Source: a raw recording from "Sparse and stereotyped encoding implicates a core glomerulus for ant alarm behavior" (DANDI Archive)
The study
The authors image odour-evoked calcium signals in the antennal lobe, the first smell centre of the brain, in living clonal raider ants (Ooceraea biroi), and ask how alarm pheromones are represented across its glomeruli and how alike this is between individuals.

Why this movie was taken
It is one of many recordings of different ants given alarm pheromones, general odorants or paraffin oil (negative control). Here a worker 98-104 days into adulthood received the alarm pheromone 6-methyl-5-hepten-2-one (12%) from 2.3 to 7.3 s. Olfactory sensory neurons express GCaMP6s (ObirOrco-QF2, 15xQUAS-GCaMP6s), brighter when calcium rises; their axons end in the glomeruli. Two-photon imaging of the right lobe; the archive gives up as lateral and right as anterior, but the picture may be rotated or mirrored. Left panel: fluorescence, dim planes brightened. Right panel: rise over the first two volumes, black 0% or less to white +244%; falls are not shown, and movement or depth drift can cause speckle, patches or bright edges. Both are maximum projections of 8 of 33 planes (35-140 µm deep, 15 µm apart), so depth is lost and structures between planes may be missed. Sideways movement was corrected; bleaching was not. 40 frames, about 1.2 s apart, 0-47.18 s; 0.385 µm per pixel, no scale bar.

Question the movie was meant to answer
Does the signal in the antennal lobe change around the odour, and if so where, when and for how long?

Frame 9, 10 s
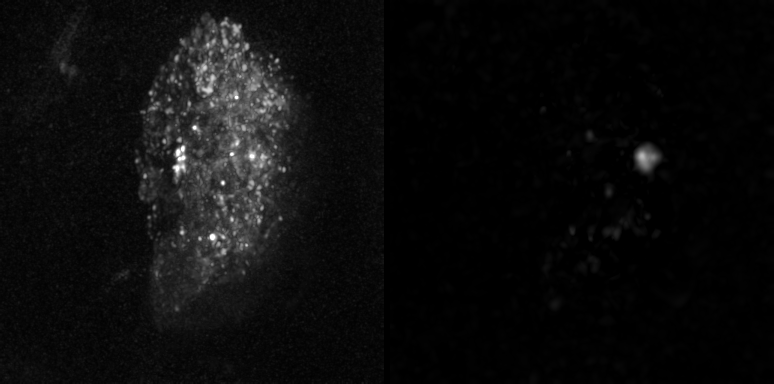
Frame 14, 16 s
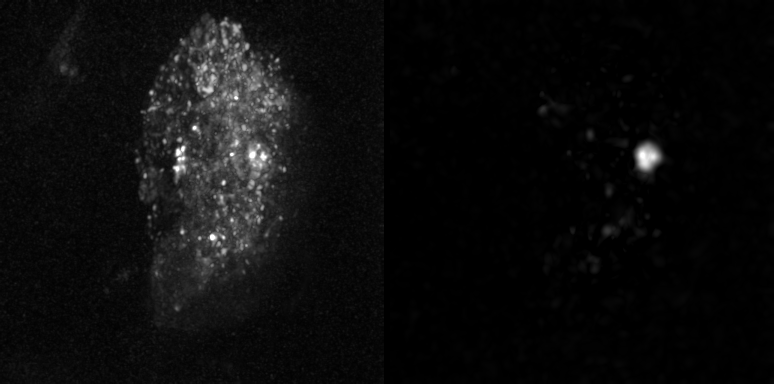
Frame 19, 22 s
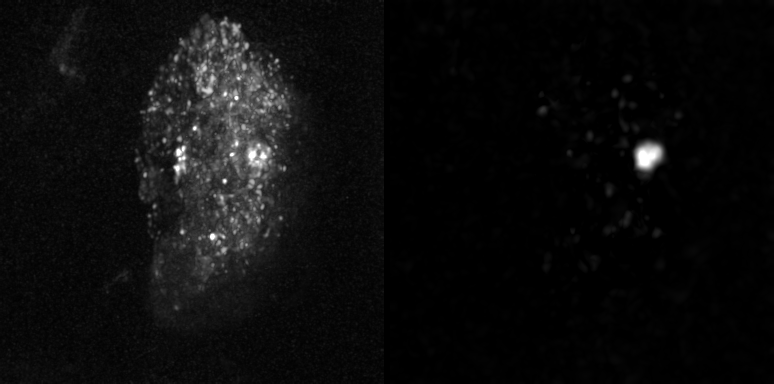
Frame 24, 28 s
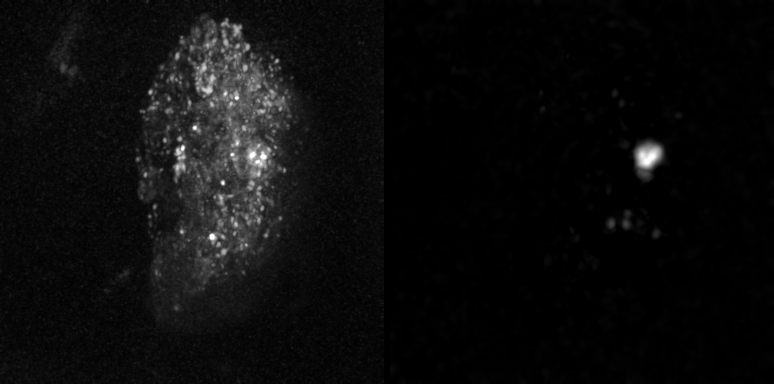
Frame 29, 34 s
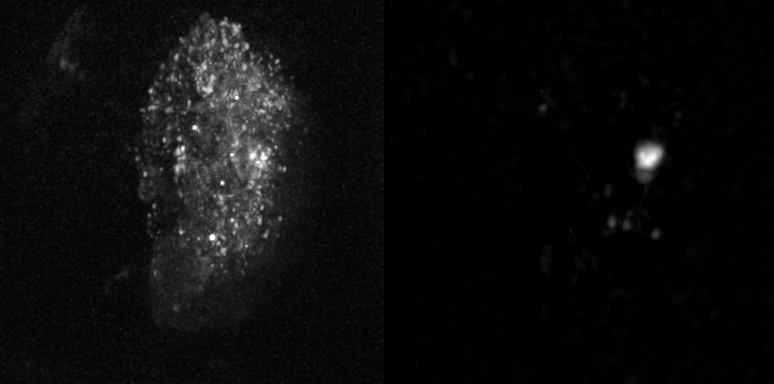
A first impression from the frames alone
Sensory terminals gain most of their calcium after the odour pulse and hold it for about 40 s. Seen: GCaMP6s rises modestly during the pulse, keeps growing to peaks at about 25 and 30 s (core clipped at the display maximum) and is only about a fifth to a quarter lower at 47 s. Established: GCaMP6s decays over seconds at most, and bleaching would lower the signal, so neither explains late growth. My summary records that a second recording of this ant with the same odour also gains most signal after the pulse. Inference: lingering odour, receptor neurons that keep firing, or slow calcium clearance. A lasting input after a brief alarm cue could act as a short-term alarm memory at the first synapse, but that is a guess.

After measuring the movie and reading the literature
Alarm smell leaves lasting calcium in one glomerulus
In both films of one ant, a 5-second puff of an alarm odour was followed by a calcium signal in one small smell-processing unit that grew mostly after the puff and was still about 70-75% of its peak at the film's end; why is untested, and similarly long signals are known in fly smell neurons.

What is untested comes first: there is no odour trace, no paraffin film and no recording of spikes, so the cause of this slow signal cannot be shown here.

What is seen is firm for one ant. In 2 of 2 films, a glomerulus-sized region brightens slowly after 6-methyl-5-hepten-2-one. In the main film the left panel starts to rise at 7.3 s, as the nominal pulse ends, reaches half height at 12-13 s, peaks near 24-25 s and keeps about 75% at 47 s. In the repeat, onset is 8.5 s and 69% is left. Of two other ants given this odour, one likely shows it through depth jumps, and one only weakly, with a silent disc beside it. The same site falls with 4-methyl-3-hexanol, in a drifting film; isopropanol gives only a weaker, shorter response in another ant. Odour selectivity is therefore not established.

The signal is not an optical accident in this ant. Never-clipped pixels keep the curve; the rest of the lobe dims by about 10%; internal puncta brighten within a fixed outline while neighbours stay. Maximum projection of 8 of 33 planes can create speckle and can hide an early rise in a dim plane, but would not make this plateau in both panels. Weaker spots nearby also rise later.

When it begins is less sure. The plane-by-plane panel shows 19-36% within the pulse, while the left-panel value is just above 80 null discs in the main film and inside them in the repeat. The laboratory's follow-up study treats frames 1-5 as baseline and frames 9-14 as peak in the same preparation, so late onset is ordinary there, probably because odour takes seconds to arrive (inference, about 65%).

Delay does not explain the further 15-20 s of growth or the half-minute plateau. Lingering odour is the simplest candidate. Slow calcium in the terminals has direct precedent: in flies, a 5 s odour gives terminal calcium for about 40-90 s, through internal stores, and terminal calcium stays high although spikes adapt. Only the example, an ant's alarm odour, is left as new.

The alarm-memory idea is unsupported: nothing shows that the signal outlasts the odour or affects later activity or behaviour, and fly receptor axons did not carry the past odour's identity. The source paper could not be opened. I judge this a well-measured case of a known kind. An odour sensor at the antenna, a clean-air purge and paraffin trials would decide it.

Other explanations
1. Depth drift or settling: against, the same puncta brighten, neighbours stay, map r 0.95-0.98, repeat film; for, settling at frames 2-3, two-volume baseline, 15 µm gaps between planes. About 3% for the main signal in this ant; a serious rival in ants B and C.
2. Projection and display: both panels are maxima over 8 of 33 planes. The right panel takes the largest rise among planes, biased upward, and makes speckle; the left panel can hide a rise in a dim plane, so it can falsely delay onset. Neither would make a 15-20 s rise and plateau in one fixed outline, seen in both panels. Clipping is excluded by never-clipped pixels. No averaging in time or excerpting: all 40 volumes are used.
3. Bleaching: wrong sign.
4. Slow or saturated GCaMP6s: adds seconds and may flatten the top; cannot alone give 15-20 s of growth (established knowledge).
5. Lingering odour: for, 12% of a ketone and a shorter, weaker isopropanol response; against, nothing measured.
6. Internal calcium stores: for, fly terminals after 5 s odour; untested in ants.
7. Spontaneous slow activity: against, similar onset and place in 2 of 2 films; the abrupt isopropanol spot shows late changes unrelated to the pulse can occur.
8. Short-term alarm memory: no evidence; fly receptor-axon after-responses did not identify the past odour.

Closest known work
NEAREST: PMC3226658 (opened, passages), fly receptor-neuron axon terminals: a 5 s odour gives calcium responses of about 40-90 s depending on odour, with a delayed second component from internal stores (InsP3 and ryanodine receptors). Same: compartment, 5 s pulse, tens of seconds. Differs: fly, bioluminescent reporter, other odours, mechanism tested. Left as new: only the example, an alarm pheromone in an ant glomerulus, in one ant clearly.
PMC11265976 (opened), same species and rig: late analysis window; 3-hexanone responses in PGb declined more slowly in old ants. Differs: general odorant; no half-minute plateau in what I read.
PMC6581506 (opened, passages), fly: terminal calcium sustained while spikes adapt. Differs: odour still present.
PMC5960692 (opened), fly: prolonged receptor-axon calcium that does not carry odour identity. Differs: species, 10 s stimulus.
PMC9941220 (opened for two words, no match): no bearing on timing.
PMC10334690 (source): not openable.
Fly 'supersustained' and mosquito 'ultra-prolonged' receptor firing are leads from memory; searches 32, 33 and 36 did not return those papers.

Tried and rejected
Rejected as main cause in the main movie: clipping, sideways motion, bleaching, repeated frames, depth drift. The rise within the pulse was tested with null discs: slightly above the maximum in the main left panel, well inside it in the repeat; not upheld, not excluded, and no right-panel null was run. An automatic region finder gave mostly movement patches in ants B and C and the 4-methyl-3-hexanol film, so frames 3-6 were used as baseline. The fall of the site in the 4-methyl-3-hexanol film may be drift or recovery from an earlier trial; trial order is not given, so it is not evidence of selectivity. Odour selectivity and glomerulus identity across ants were not established. Not run: raw-plane analysis, paraffin control, odour trace.

